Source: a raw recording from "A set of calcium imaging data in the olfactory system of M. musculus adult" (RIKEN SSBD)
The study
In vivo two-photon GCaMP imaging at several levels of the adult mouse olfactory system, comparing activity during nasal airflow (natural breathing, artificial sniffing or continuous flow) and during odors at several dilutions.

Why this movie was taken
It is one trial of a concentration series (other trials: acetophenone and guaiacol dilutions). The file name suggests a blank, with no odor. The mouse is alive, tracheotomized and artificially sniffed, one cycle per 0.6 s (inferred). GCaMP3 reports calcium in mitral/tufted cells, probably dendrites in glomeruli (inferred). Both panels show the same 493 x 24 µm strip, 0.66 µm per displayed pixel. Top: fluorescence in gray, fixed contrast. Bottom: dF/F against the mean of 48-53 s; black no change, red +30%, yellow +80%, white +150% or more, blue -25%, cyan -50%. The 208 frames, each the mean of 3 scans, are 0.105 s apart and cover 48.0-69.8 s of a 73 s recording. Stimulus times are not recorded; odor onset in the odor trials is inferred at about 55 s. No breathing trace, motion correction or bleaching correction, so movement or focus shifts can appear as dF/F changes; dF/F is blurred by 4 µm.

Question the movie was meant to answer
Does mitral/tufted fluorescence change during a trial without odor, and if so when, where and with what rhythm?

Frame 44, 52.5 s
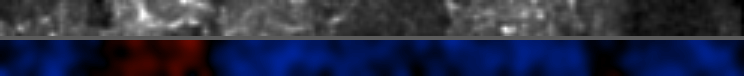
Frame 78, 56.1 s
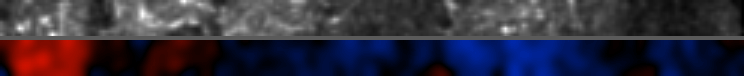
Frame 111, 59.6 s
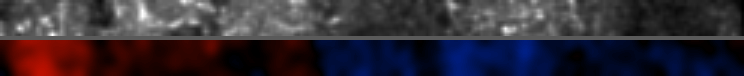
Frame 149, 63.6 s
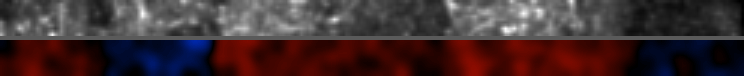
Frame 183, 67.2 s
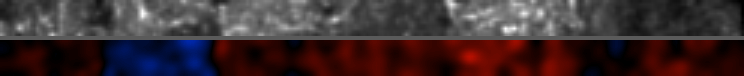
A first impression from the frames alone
A distant glomerulus is held low while nearer ones are largely spared. The bright neuropil is repeatedly the lowest region at 57.3-60.4 s, starting sharply at its border, and is still below average at 61.7 s when the compartment beyond the antiphase glomerulus is clearly high. By 62.3 s it is high. The notes report peaks falling from about 10% to about 4% and recovering to 12% within a cycle of the near-end response ending. The intervening antiphase glomerulus and the compartment beyond it are not similarly held down. This skips near neighbours, so if it is inhibition it is selective rather than graded with distance, possibly through short-axon cells. Direct suppression of this glomerulus's own receptor neurons by the same stimulus is an equally serious alternative.

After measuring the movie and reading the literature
One olfactory patch dips while another is excited
In one trial labelled as having no odor, a patch of olfactory-bulb tissue about 0.3 mm from a strongly excited patch dimmed by about 8% for the 11 sniffs of that excitation, but similar dips also occur spontaneously and nothing here shows that one patch caused the other.

The tests that would settle the cause could not be run: there is no second blank, no receptor-axon recording, no stimulus trace and no axial reference. This is one event in one movie.

The first reader saw a bright mitral/tufted region (E), about 300 µm from an excited near-end glomerulus (A), held low while nearer regions were spared. The low period is there. With gamma undone and the 0.6 s sniff averaged out, E is near 0% before the event, -7.8% at 57-61.4 s, and +0.7% afterwards. E's mean is below all 16 comparison sniffs in 11 of 11 sniffs of A's event, and its sniff amplitude in 10 of 11; all five subdivisions of E show it. Amplitude falls from 16.6 to 13.2% and returns, without a phase shift. E's peak is back at +17% at 62.32 s, the first sniff without A's boost.

The dip is not confined to E. The dim tissue before it (D) and the far edge of C fall 5-8%, and E 7-10%. So the lowered stretch spans about 210-405 µm along the strip, skipping the antiphase glomerulus and most of C. The sharp border partly reflects brightness.

Chance is a serious rival. Before any stimulus in Gua2700, E's mean moves 9.7 points and its amplitude falls 22%, and mean and amplitude rise and fall together in E in 5 of 5 movies. The amplitude loss is therefore not independent evidence. Against A's window the dip has p=0.002; with free choice of window and region, p=0.29. In-plane motion was below 0.1 µm. Flat or rising neighbours argue against a focus shift but do not exclude one. Scan averaging, smoothing and gamma cannot produce a 6 s dip in one region; the short excerpt does limit the view of slow drift.

Does A inhibit E? The evidence leans against it. A falls from 65 to 25% while E reaches its lowest level, and within the event the two correlate at +0.47. In Gua2700, E rises during A's late peak; acetophenone drives E directly in three of three movies. In Acp2700, glomerulus B loses most of its sniff response during odor, so suppression during a stimulus does occur here.

I put reduced input from an unrecorded stimulus at 35%, chance at 35%, inhibition by A at 20%, and focus or recording causes at 10%. Suppressed mitral/tufted calcium with reduced glutamate input (PMC8059884) and sparse inhibition unrelated to distance (PMC6367436) are both known. The source paper, probably Iwata et al. 2017, could not be opened.

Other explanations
1. Spontaneous slow fluctuation coinciding by chance, about 35%. For: one event; in Gua2700 baseline E makes a mean excursion of 9.7 points with a 22% amplitude fall, with the same mean-amplitude coupling as here; familywise p=0.29; the second-largest contrast in the blank, in D, is also a spatial neighbour. Against: p=0.002 for A's window; end matched to a single sniff; in Gua2700 C and D drift with E (r=0.83, 0.88), whereas in the blank C does not fall.
2. Selective inter-glomerular inhibition of E and D by A (short-axon, granule or other cells), about 20%. For: B and most of C spared; onset over about 2 sniffs; sparse, distance-independent inhibition is known (PMC6367436). Against: A's one-sniff mean falls from 64.6 to 25.2% at 60-61 s while E is lowest then; A-E correlation within the event is +0.47; no A-E anticorrelation before stimulus in 4 of 5 movies (r=+0.19 to +0.76; -0.39 in Gua2700); most glomeruli lie outside the strip, so A need not be the source.
3. Focus shift or another recording cause, about 10%. For: no axial reference; E's decrease scales with brightness (r=-0.83), no differently from sniff amplitude (-0.84), and a focus change could lower both mean and amplitude. Against: image correlation in E 0.9913 before and 0.9914 during; B and C flat or up; the late displacement after 66 s does not lower E's mean.

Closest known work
Nearest: PMC6367436 (passages opened): mitral/tufted cells inhibited by about 5% of surrounding glomeruli, unorganised, rate constant up to 1 mm. Same: selective and not graded with distance. Differs: optogenetic drive, spikes, known cause. Left as new: only that such a pattern may appear once in a nominal blank, in glomerular calcium, with unknown cause.
PMC8059884 (passages opened): suppressed mitral/tufted calcium nearly always has suppressed glutamate input; favours the input side. Differs: odors, dual-color imaging.
PMC4801895 (passages opened): inhibition over more than five glomerular diameters, inhomogeneous but distance-dependent, under 50 ms; it summarises Fantana 2008 (sparse, distance-independent). Differs: brief, electrophysiological.
PMC11908152 (passages opened): mitral/tufted glomeruli with more suppression as excitation elsewhere rises. Same kind of readout; awake mice, known odors.
PMC7335155 (passages opened): receptor-neuron antagonism and inhibitory responses; input side only.
PMC13116878 (passages opened): airflow-dependent basal glomerular activity.
Economo 2016 (PMC6474342) is not in the collection; Iwata 2017 and Inagaki 2020 not read.

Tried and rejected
In-plane motion as cause: rejected, <0.1 µm in the window. Saturation and repeated frames: none. Sampling alias or phase shift as cause of lower peaks: rejected by harmonic fits. The amplitude fall as evidence beyond spontaneous variation: my first comparison (largest dip from baseline average 11%) was too lenient; the highest-to-lowest fall reaches 22% before stimulus in Gua2700, so I dropped that claim. Pixel pattern in E to separate focus from activity: uninformative. A-E relation within the event as evidence for inhibition: came out positive. Processing as cause: averaging of 3 scans, smoothing, gamma and 8-bit display cannot create a 6 s dip in one region; the dF/F baseline (48-53 s) does not matter because flanking periods on both sides were used; the excerpt starts at 48 s, which limits the estimate of slow drift. First motion script failed and was rerun.

